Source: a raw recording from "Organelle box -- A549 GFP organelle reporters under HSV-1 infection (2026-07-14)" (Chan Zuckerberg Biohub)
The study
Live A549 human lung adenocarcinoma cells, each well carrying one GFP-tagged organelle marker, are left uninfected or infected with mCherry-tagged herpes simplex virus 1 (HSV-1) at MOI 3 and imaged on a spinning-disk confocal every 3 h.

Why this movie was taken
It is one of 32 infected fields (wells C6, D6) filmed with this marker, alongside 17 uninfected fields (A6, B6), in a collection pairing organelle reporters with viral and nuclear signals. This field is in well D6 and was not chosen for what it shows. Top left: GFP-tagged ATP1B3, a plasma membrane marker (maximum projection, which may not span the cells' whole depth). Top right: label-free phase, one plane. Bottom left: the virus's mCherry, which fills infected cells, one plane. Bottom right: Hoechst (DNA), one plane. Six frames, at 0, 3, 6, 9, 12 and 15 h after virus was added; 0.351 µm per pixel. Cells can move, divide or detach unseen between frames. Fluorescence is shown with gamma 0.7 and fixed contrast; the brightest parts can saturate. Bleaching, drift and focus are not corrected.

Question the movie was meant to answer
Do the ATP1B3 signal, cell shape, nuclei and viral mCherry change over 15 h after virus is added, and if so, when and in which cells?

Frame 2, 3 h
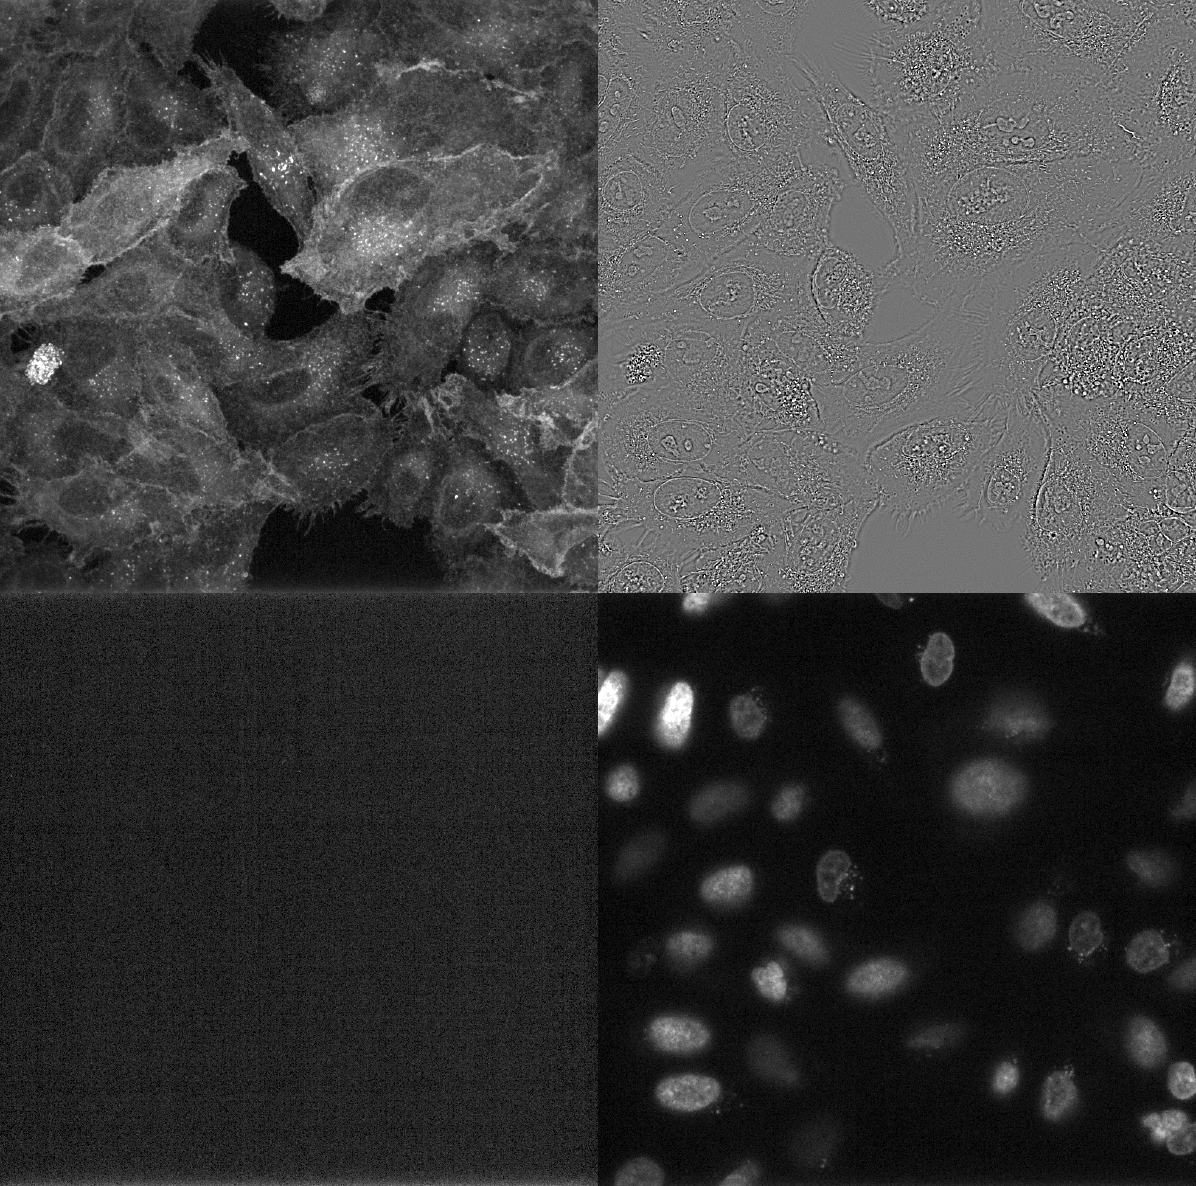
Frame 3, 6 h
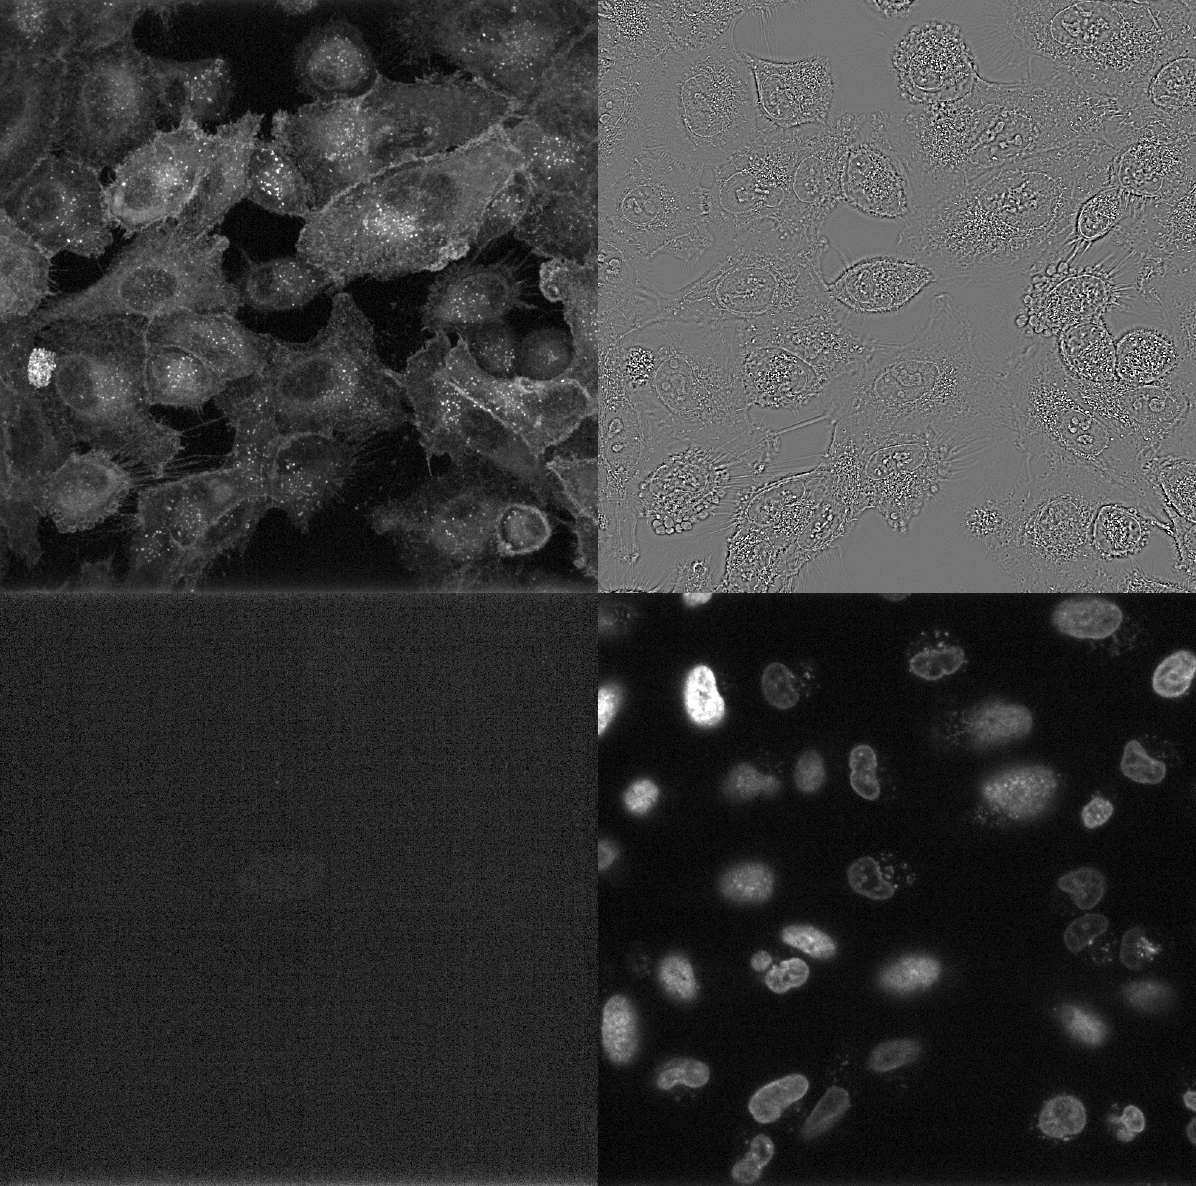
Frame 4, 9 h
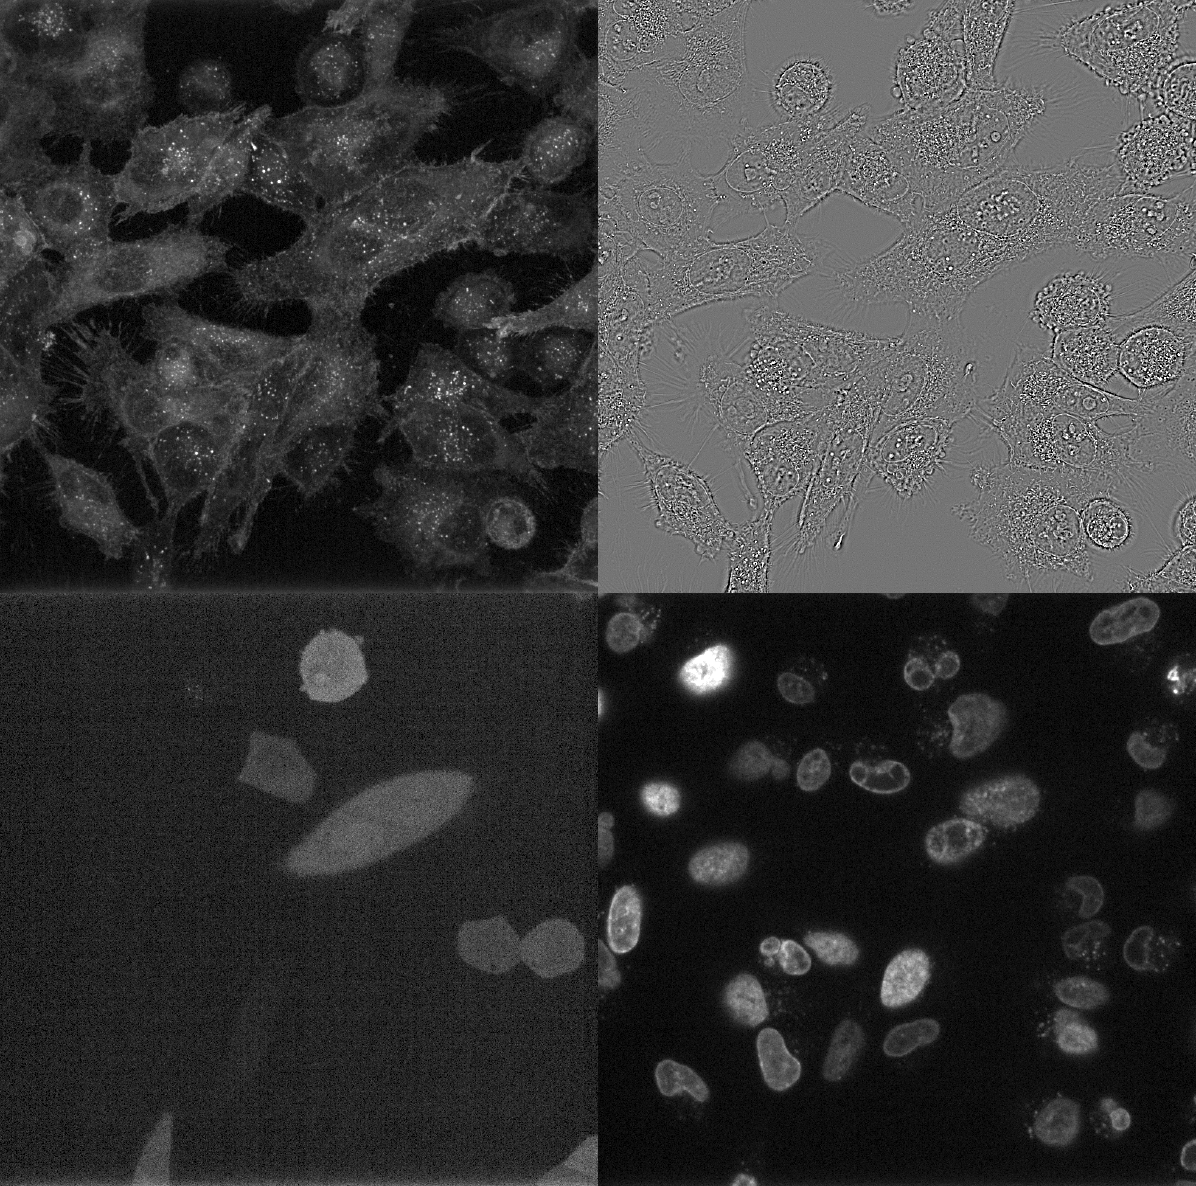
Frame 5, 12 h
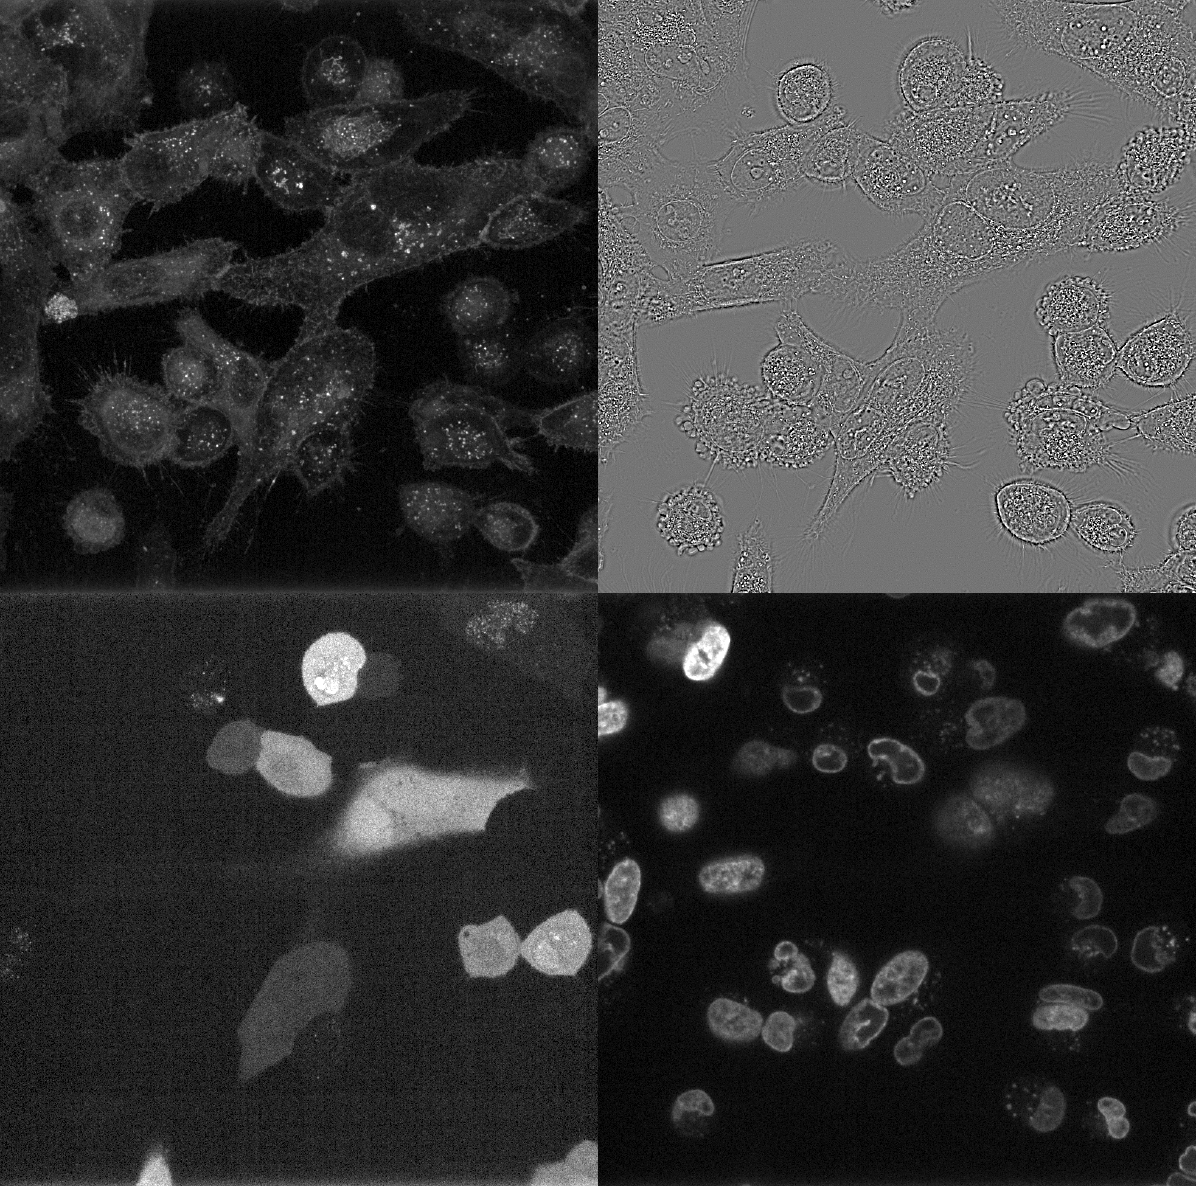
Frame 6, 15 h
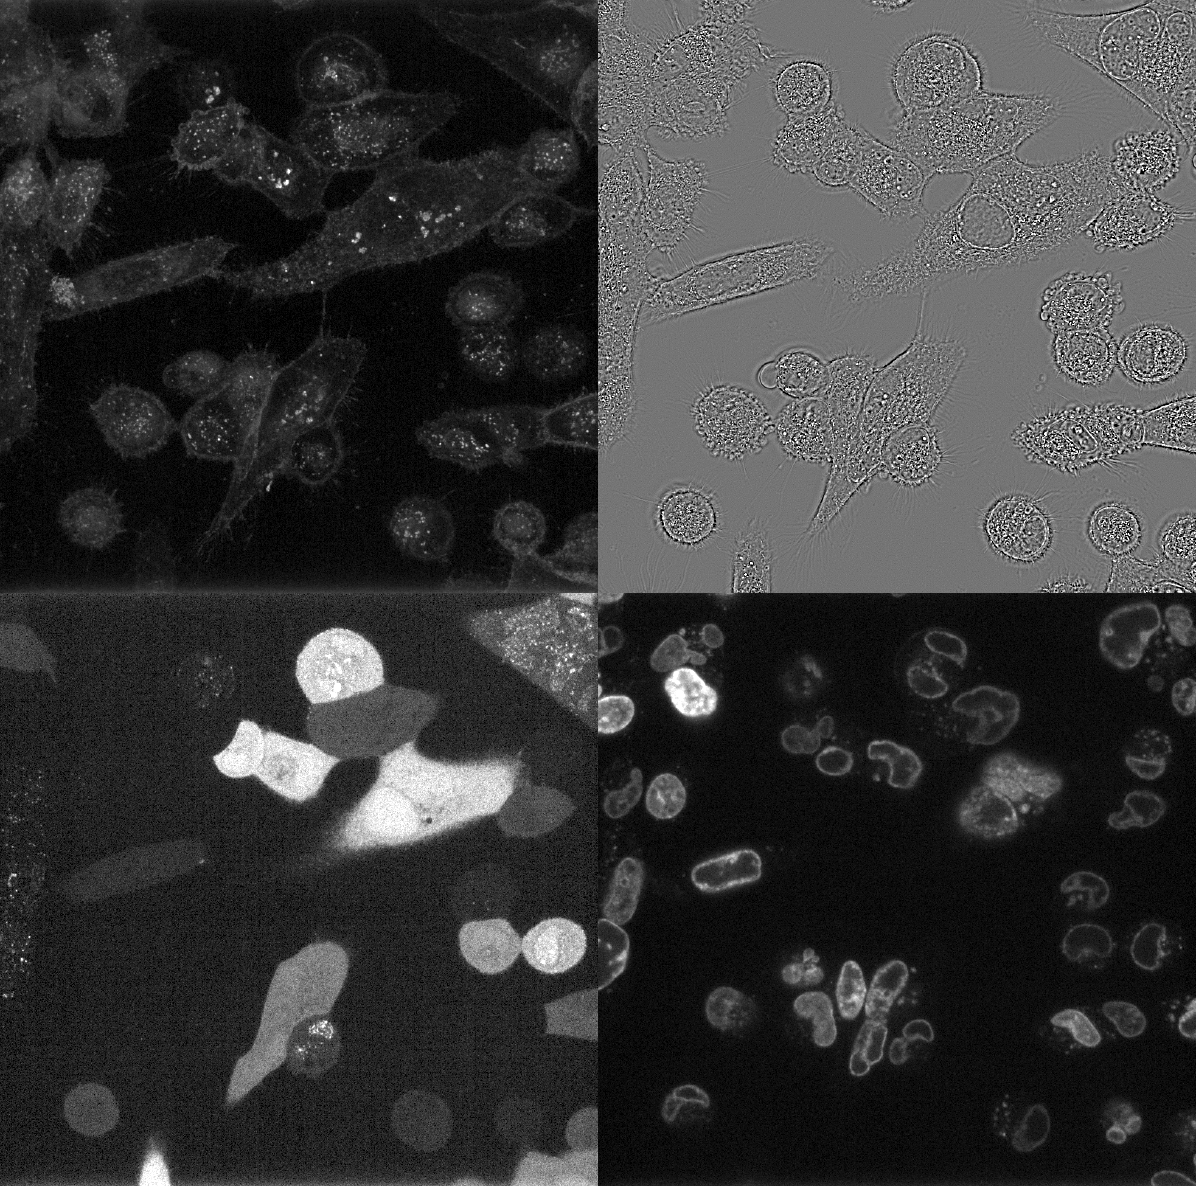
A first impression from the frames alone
The first mCherry-positive cell disappears into a large neighbour, and one of the two enclosed nuclear regions stays much richer in mCherry. Seen: at 6 h mCherry faintly fills only a small lens-shaped cell. At 9 h it fills a body several times larger with a subtle rounded sub-outline at one end. At 12 and 15 h that end holds a sharply bounded, nucleus-sized oval brighter than the rest, and Hoechst shows two abutting nuclei. Inference: the cells may have fused, with the two nuclei at different stages of infection. Alternatively, the small cell persists as a body lying on or inside the large one (cell-in-cell). A freely mixing cytosolic reporter should fill both nuclei similarly, so the persistent asymmetry needs explaining. Independent infection with overlap remains possible.

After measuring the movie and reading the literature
Herpes-infected cell appears to fuse with its neighbour
A small herpes-infected cell and its large neighbour appear to become one two-nucleus body in which the virus's red protein is shared, and similar events are seen in two of three other infected fields.

The untested parts come first. There is no mCherry z-stack, no image between 3 h points, no stain for viral stage and no fusion-blocked control. The membrane marker could not separate fused from touching cells.

What is seen: at 6 h a small lens-shaped A549 cell expresses viral mCherry while its large neighbour is near background (0.028-0.033 against 0.010-0.012). At 9 h the small cell is no longer separate. Two nuclei lie side by side in one mCherry body, nuclei pair one-to-one by eye, and the far ends read 0.168 and 0.162. At 12-15 h the thin left end is dimmer (0.270 against 0.468, then 0.610 against 0.714).

That this is fusion is inferred, at about 80%. Three of five candidate bodies, in three of four infected movies and both infected wells, go from unequal cells to one body with near-equal mCherry: this one, a pair in field_D_6_5 (0.429 and 0.003-0.005, then 0.47-0.54) and a triple in field_C_6_13. Two further candidates were negative beforehand and cannot be tested this way. Independent infection remains the main rival: unrelated pairs match within 5% in 5% of cases, but near pairs do so in 7 of 40, some possibly nuclei of one cell.

The bright oval is a nucleus, not an enclosed cell, as far as these planes show. It is 10-17% brighter than its partner, not 'much richer'. The known donor's nucleus is the brighter one in three of three bodies, by about 1.1-1.3x. The main pair lies in the ordinary range, so nuclear geometry, accessible volume and focus are enough.

I tested whether the nuclei are at different stages and the result is mixed. Rim-concentrated Hoechst, a known mark of HSV-1 remodelling, is higher in the donor or smaller nucleus in four of five bodies at first but three of five at the last frame measured. It is opposite in the field_D_6_5 left pair (0.91 against 1.77), and in the main body the difference existed before fusion and comes with a difference in focus.

Data handling: mCherry is one plane, so projection cannot have created its evenness; a single plane can hide stacked borders and alter nuclear brightness. GFP projection can hide borders. Gamma was removed; saturation affects 15 h, not 9 h. Sparse frames could hide identity swaps.

HSV-1 fusion is known, though said to be rare without syncytial mutations or drug (PMC5962101). The strain is not given. What remains is three live examples in A549; literature search was limited.

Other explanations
1. Independent infection of the large cell, bodies overlapping or abutting: about 12%. For: many cells turn positive at 9-12 h and near pairs match within 5% in 7/40. Against: far-end equality at 9 h, no step, and two further bodies equalising.
2. Cell-in-cell: about 4%. For: rounded, sharp oval. Against: it fits a nucleus without a visible rim of cytoplasm, and mCherry fills both ends. A rim below resolution is not excluded.
3. Wrong identity between 3 h frames: about 4%. Against: one-to-one nuclear pairing by eye.
4. For the brighter oval, two nuclei at different infection stages in shared cytoplasm: about 25%. For: smaller or donor nucleus has higher rim/interior Hoechst in 4 of 5 bodies at first fused frame. Against: field_D_6_5 left is opposite (donor 0.91, recipient 1.77), field_D_6_5 centre reverses at 15 h (0.93, 1.05), so only 3 of 5 at the last frame measured; the measure tends to rise with edge sharpness; the post-fusion values of both main nuclei fall in or at the edge of the uninfected 5-95% range 0.44-0.86 (n=248). The correlation of nuclear mCherry excess with rim/interior is weak (rho 0.24, p 0.02, n=90) and by time reaches p<0.05 only at 9 h (p 0.02, 0.23, 0.08). Viral stage markers were not imaged.

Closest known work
Nearest, opened by passages: PMC5962101, HSV-1 in Vero cells. It says fusion rarely occurs in HSV-1 infection but syncytial mutations or salubrinal cause it; gB-syn mutants fuse best with uninfected neighbours, gK-syn with infected ones. Same: HSV-1 cell fusion within 12-18 h. Differs: fixed population counts, no live reporter sharing. Left as new: only live examples in A549, 3 clear bodies, with reporter sharing.
PMC13556964 (opened by passages): review of syncytium-forming HSV-1; no live heterokaryon seen in the passages.
PMC6832731 (opened by passages): stepwise chromatin marginalisation in HSV-1 infected Vero and B cells; no fused cells in the passages read.
PMC10374626, PMC7948757 (opened by word search only): single-cell HSV-1 state or stage; no relevant hit for syncytia or multinucleation.
PMC10892784 (not opened; abstract opening): HSV-1 ANG gB enhances cell-cell fusion.

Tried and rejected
GFP line profiles as a membrane test: rejected; mid/end ratio 1.6-1.8 between the nuclei, 1.3-3.2 at actual or presumed borders.
Automatic mCherry segmentation at 6 h: failed on background.
Hoechst rim/interior as a stage test: rejected as decisive. Infected-well mCherry-positive nuclei are higher as a group (median 1.08, n=141) than mCherry-negative (0.80, n=167) and uninfected (0.58, n=248), so the measure finds infection, but it depends on focus and went against staging in field_D_6_5 left. My first draft used the main-body values alone.
Pre-existing binucleate in field_C_6_1 as a control: nuclei did not segment separately, so no result.
Automatic nuclear/cytoplasm ratio at 12-15 h (1.58, 1.47 for the oval) is biased by the thin edge; direct nucleus ratios were used.
field_D_6_5 centre at 15 h: about half of nuclear pixels saturated, so its mCherry ratio is not usable.

